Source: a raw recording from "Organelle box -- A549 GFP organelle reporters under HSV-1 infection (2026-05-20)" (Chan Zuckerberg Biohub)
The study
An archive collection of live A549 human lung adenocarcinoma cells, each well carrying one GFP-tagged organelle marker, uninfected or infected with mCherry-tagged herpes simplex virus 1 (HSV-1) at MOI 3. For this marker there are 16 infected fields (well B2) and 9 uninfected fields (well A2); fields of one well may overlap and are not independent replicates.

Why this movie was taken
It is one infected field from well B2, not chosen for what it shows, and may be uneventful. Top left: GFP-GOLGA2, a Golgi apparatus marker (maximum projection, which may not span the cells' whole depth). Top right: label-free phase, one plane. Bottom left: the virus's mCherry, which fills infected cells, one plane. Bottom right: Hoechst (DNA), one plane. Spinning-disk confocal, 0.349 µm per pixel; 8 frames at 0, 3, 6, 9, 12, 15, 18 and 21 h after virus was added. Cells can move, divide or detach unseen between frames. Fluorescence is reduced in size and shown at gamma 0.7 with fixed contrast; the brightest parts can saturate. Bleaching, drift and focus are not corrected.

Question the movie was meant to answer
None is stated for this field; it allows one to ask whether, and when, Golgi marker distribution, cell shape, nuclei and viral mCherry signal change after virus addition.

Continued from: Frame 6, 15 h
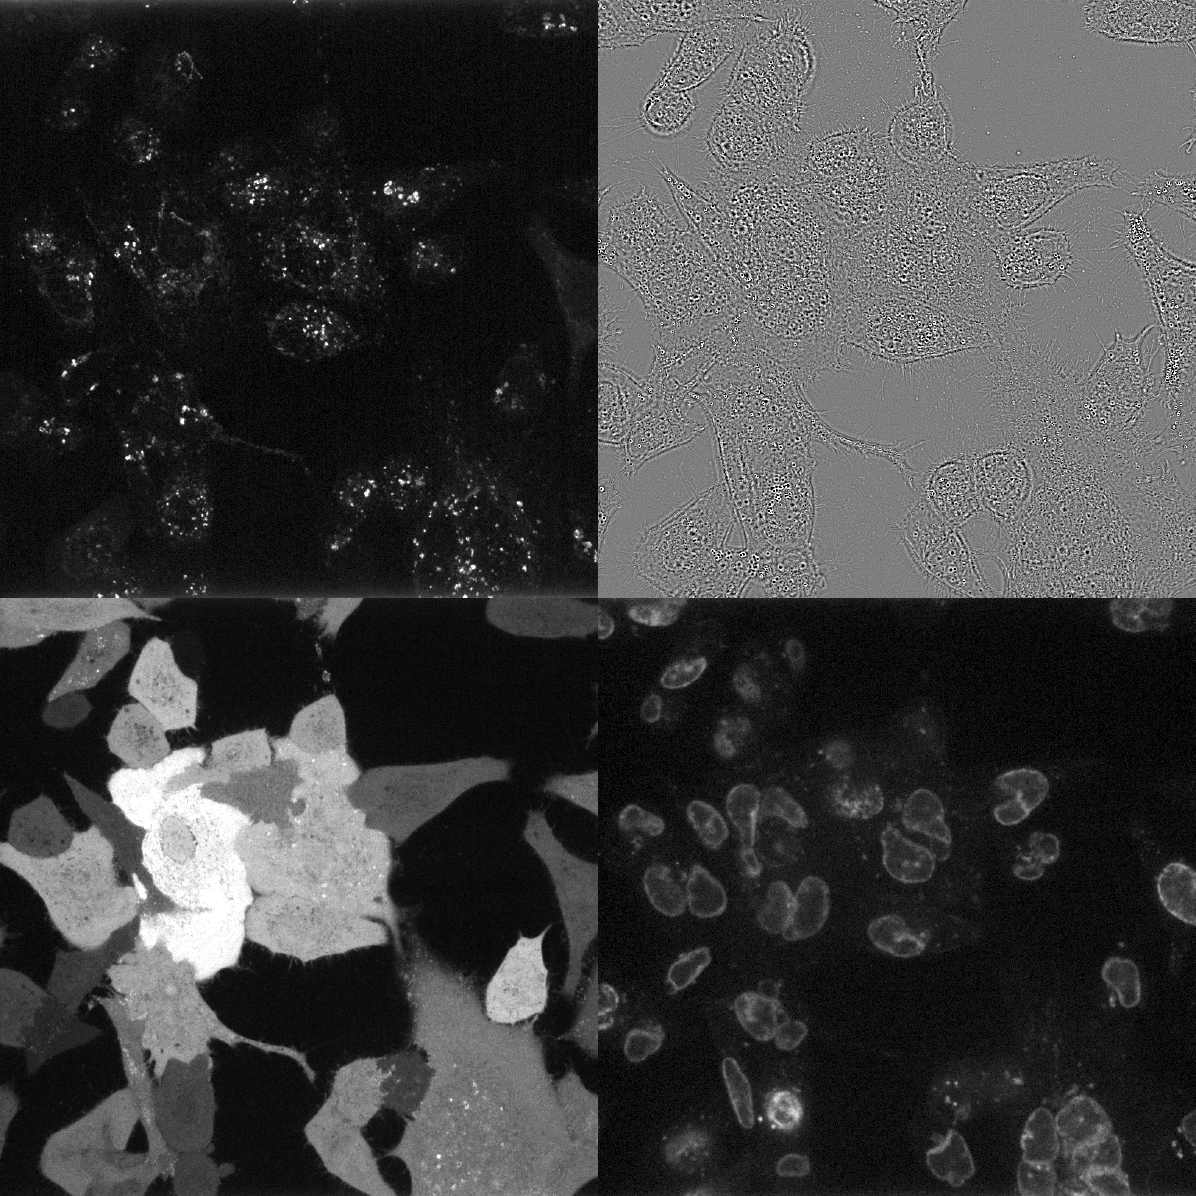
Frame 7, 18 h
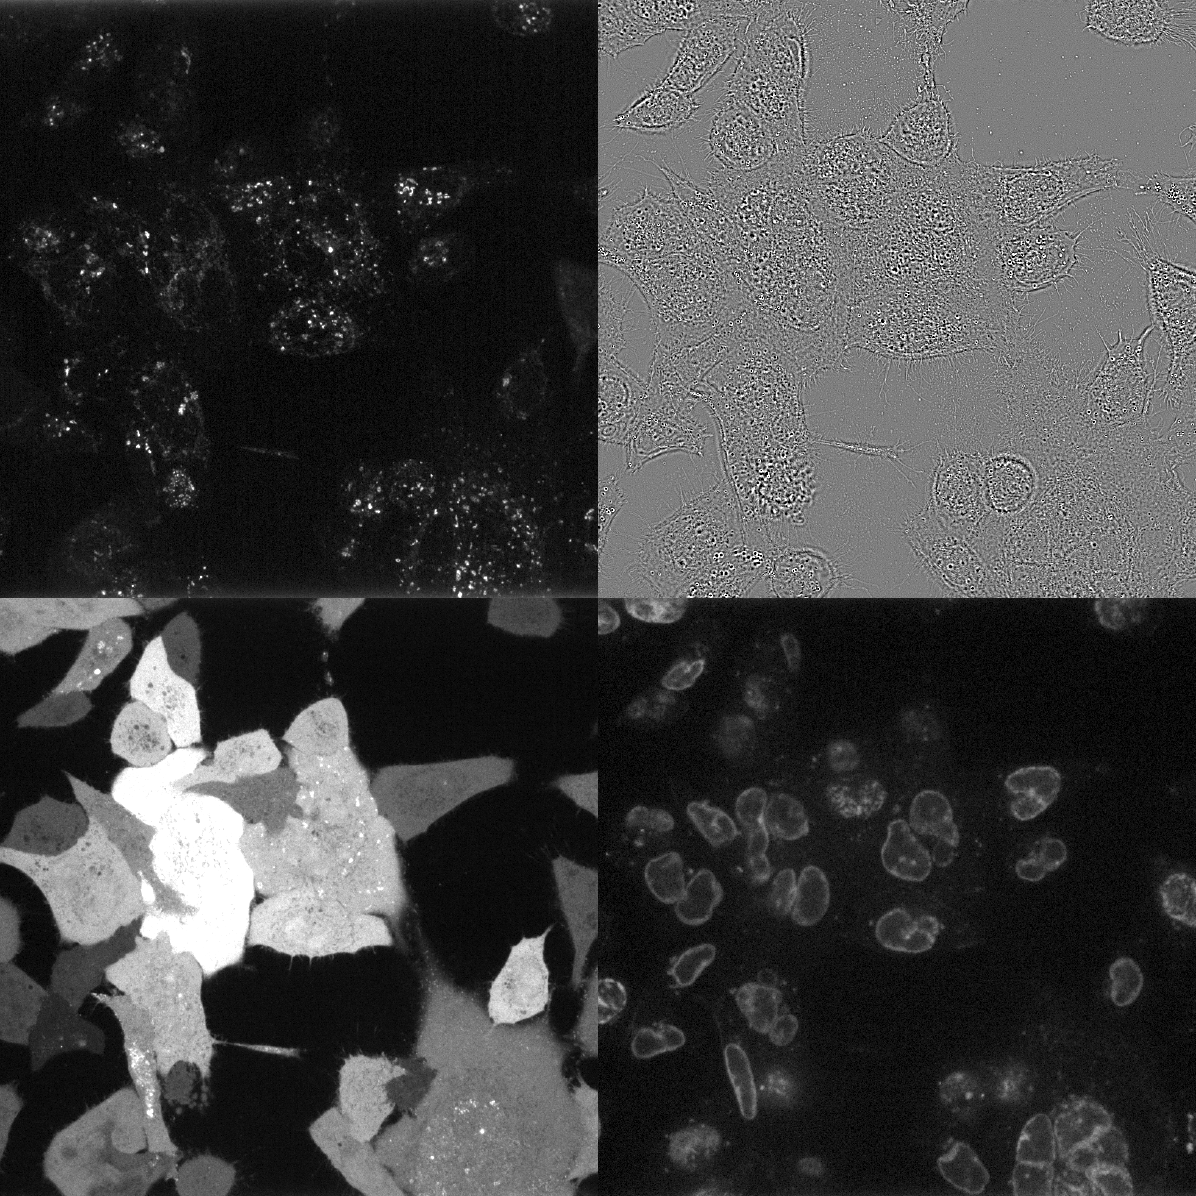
Late infection is now reaching the cells that had held out. The triangular cell's clustered GOLGA2 has opened into many puncta, so its Golgi was delayed rather than resistant, and the small isolated cell has lost most of its discrete spots. The oval cell now outshines the flat cell in mCherry, again arguing against fusion, and a nearly dark cell at the upper edge of the group has turned clearly positive.

In the flat cell, whose overall level is nearly steady, bright mCherry puncta have multiplied, and in a slender cell below the group they have become large bodies. Lysosomes or autophagosomes are probably taking up the protein, since mCherry resists acid and proteases. Several other expressers contain rounded mCherry-free spaces, probably vacuoles, suggesting membrane stress.

One weakly expressing cell has begun to die, probably by apoptosis. This Hoechst-bright cell below the flat cell's neighbours has contracted into a coarse, granular mass with small mCherry-filled blebs along its edge, and its GOLGA2 has collapsed into a tight ball of puncta. Its nucleus is faint and granular, probably partly lifted out of plane. The cell above it has thinned its long arm to a fibre. The granular nucleus seen at 15 h persists, making a brief focus change less likely, yet its cell and most others stay attached.

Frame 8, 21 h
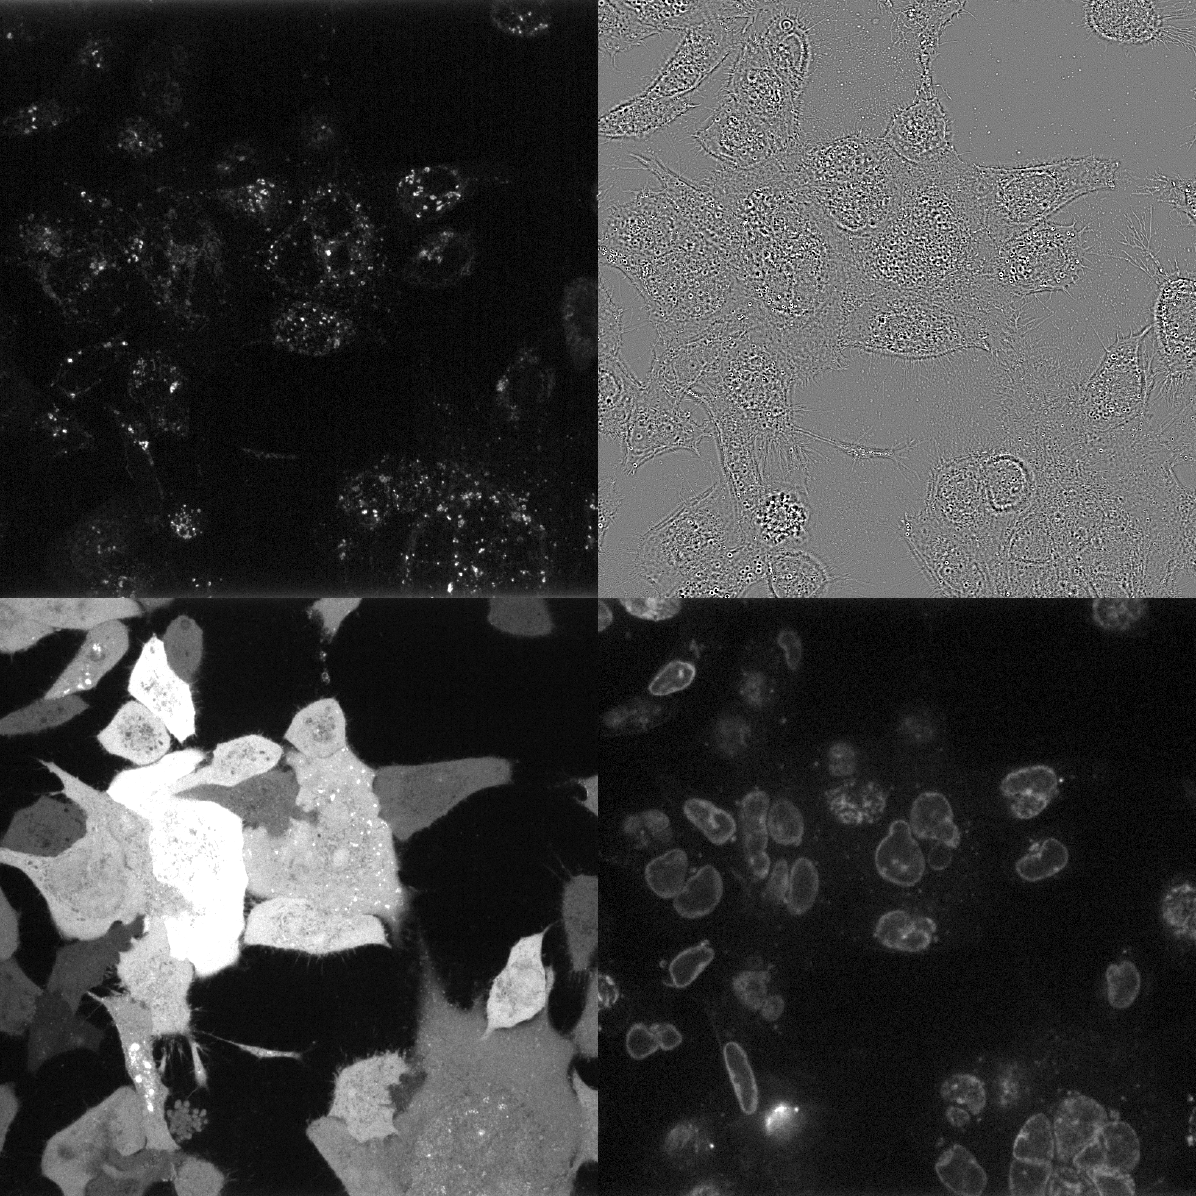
The weakly infected cell that began blebbing at 18 h is now far advanced in death, probably by apoptosis, while most heavily infected neighbours stay attached. It has broken into a detached-looking cluster of mCherry-filled blebs with GOLGA2 puncta still inside, and its chromatin has become compact and intensely Hoechst-bright, so the faint nucleus at 18 h was not just a focus shift. HSV-1 proteins restrain apoptosis in other work (PMC4859980); low viral expression may have left this cell less protected. The cell above it has retracted farther, leaving several adhesion fibres.

On the far side of the brightest territory, a dim strip-shaped cell has risen to about its neighbour's mCherry level, and their former border is no longer evident. Late fusion could explain this, but the neighbour did not clearly dim and parts of the strip are slightly brighter, so independent catch-up remains possible. The flat and oval cells still keep their seam.

The triangular cell's GOLGA2 puncta now encircle its nucleus, supporting delayed dispersal. The small cell below it still has no detectable mCherry, although its Golgi is loosened and its chromatin rimmed. mCherry bodies in the slender cell persist and enlarge only modestly, consistent with continuing lysosomal or autophagic accumulation.

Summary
A549 cells normally gather linked Golgi stacks beside the nucleus, where GM130 (GOLGA2) helps maintain the ribbon. HSV-1 expresses its genes in the nucleus and later uses Golgi-related membranes. At 0 h most Golgi were compact. By 3 h one flat cell was faintly mCherry-positive, with a scattered Golgi. By 6 h several cells expressed mCherry, formerly separate nuclei shared two broad, probably fused territories, many cells had retracted or rounded, and some nuclei showed rimmed chromatin, as expected when replication compartments expand. By 9 h most cells were detectably positive, and levels diverged widely by 12 h as some cells respread. GOLGA2 broke into scattered puncta cell by cell; the triangular cell held out until 18 h, and by 21 h compact ribbons were rare. Bright mCherry puncta, probably lysosomal or autophagic, accumulated in some expressers. Most cells stayed attached, but one weak expresser was blebbing by 18 h and had condensed chromatin at 21 h, probably apoptosis. Fusion between the flat cell and its neighbour was not supported.

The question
The movie answers it partly. mCherry is barely detectable at 3 h, in about a quarter of nuclei at 6 h and in roughly 70% by 9 h. Retraction and rimmed chromatin are evident at 6 h. Golgi dispersal begins in early expressers by 3–6 h and spreads through 12–21 h: the share of GOLGA2 signal area in large clusters falls from 91% at 0 h to 13% at 21 h. Two other infected fields fall to 15–24%, whereas three uninfected fields stay at 82–96% throughout. Uninfected cells also stay spread, divide and fill their gaps. Thus time in culture and bleaching do not explain dispersal or retraction, although fields within one well per condition are not independent replicates. Visible mCherry neither sets the moment of dispersal nor is required for it: the triangular cell was faintly positive at 9 h but dispersed by 18 h, while a small cell beside it loosened its Golgi and rimmed its chromatin from 12 h without detectable mCherry. Three-hour gaps hide transitions, and replication compartments were not labelled.

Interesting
1. The large dimmer territory held two groups of nuclei at 6 h, one cluster by 9 h and a tight rosette by 21 h. At 3 h several of these nuclei lay apart with their own Golgi. It is probably a syncytium whose nuclei are pulled together, perhaps by microtubule motors. Mixing cells with two different cytoplasmic labels, imaging a membrane marker and inhibiting dynein would test this.

2. Cells rounded by 6 h, some before detectable mCherry, and several respread by 12–15 h. Uninfected fields did not do this, so it follows virus addition; whether it needs viral gene expression, rather than particles or other inoculum components, is unknown. UV-inactivated virus and mock inoculum imaged every few minutes would separate these.

3. The cell that died had one of the three brightest nuclei at 0 h, expressed mCherry late and weakly, and rounded with a shrunken nuclear profile at 9 h before respreading. The cells at the positions of the other two bright nuclei expressed mCherry by 9 h and showed no death, so high DNA content alone is a poor explanation; low viral protection from apoptosis or earlier damage is a guess from one cell. Measuring initial Hoechst, mCherry and caspase activity across fields would test it.

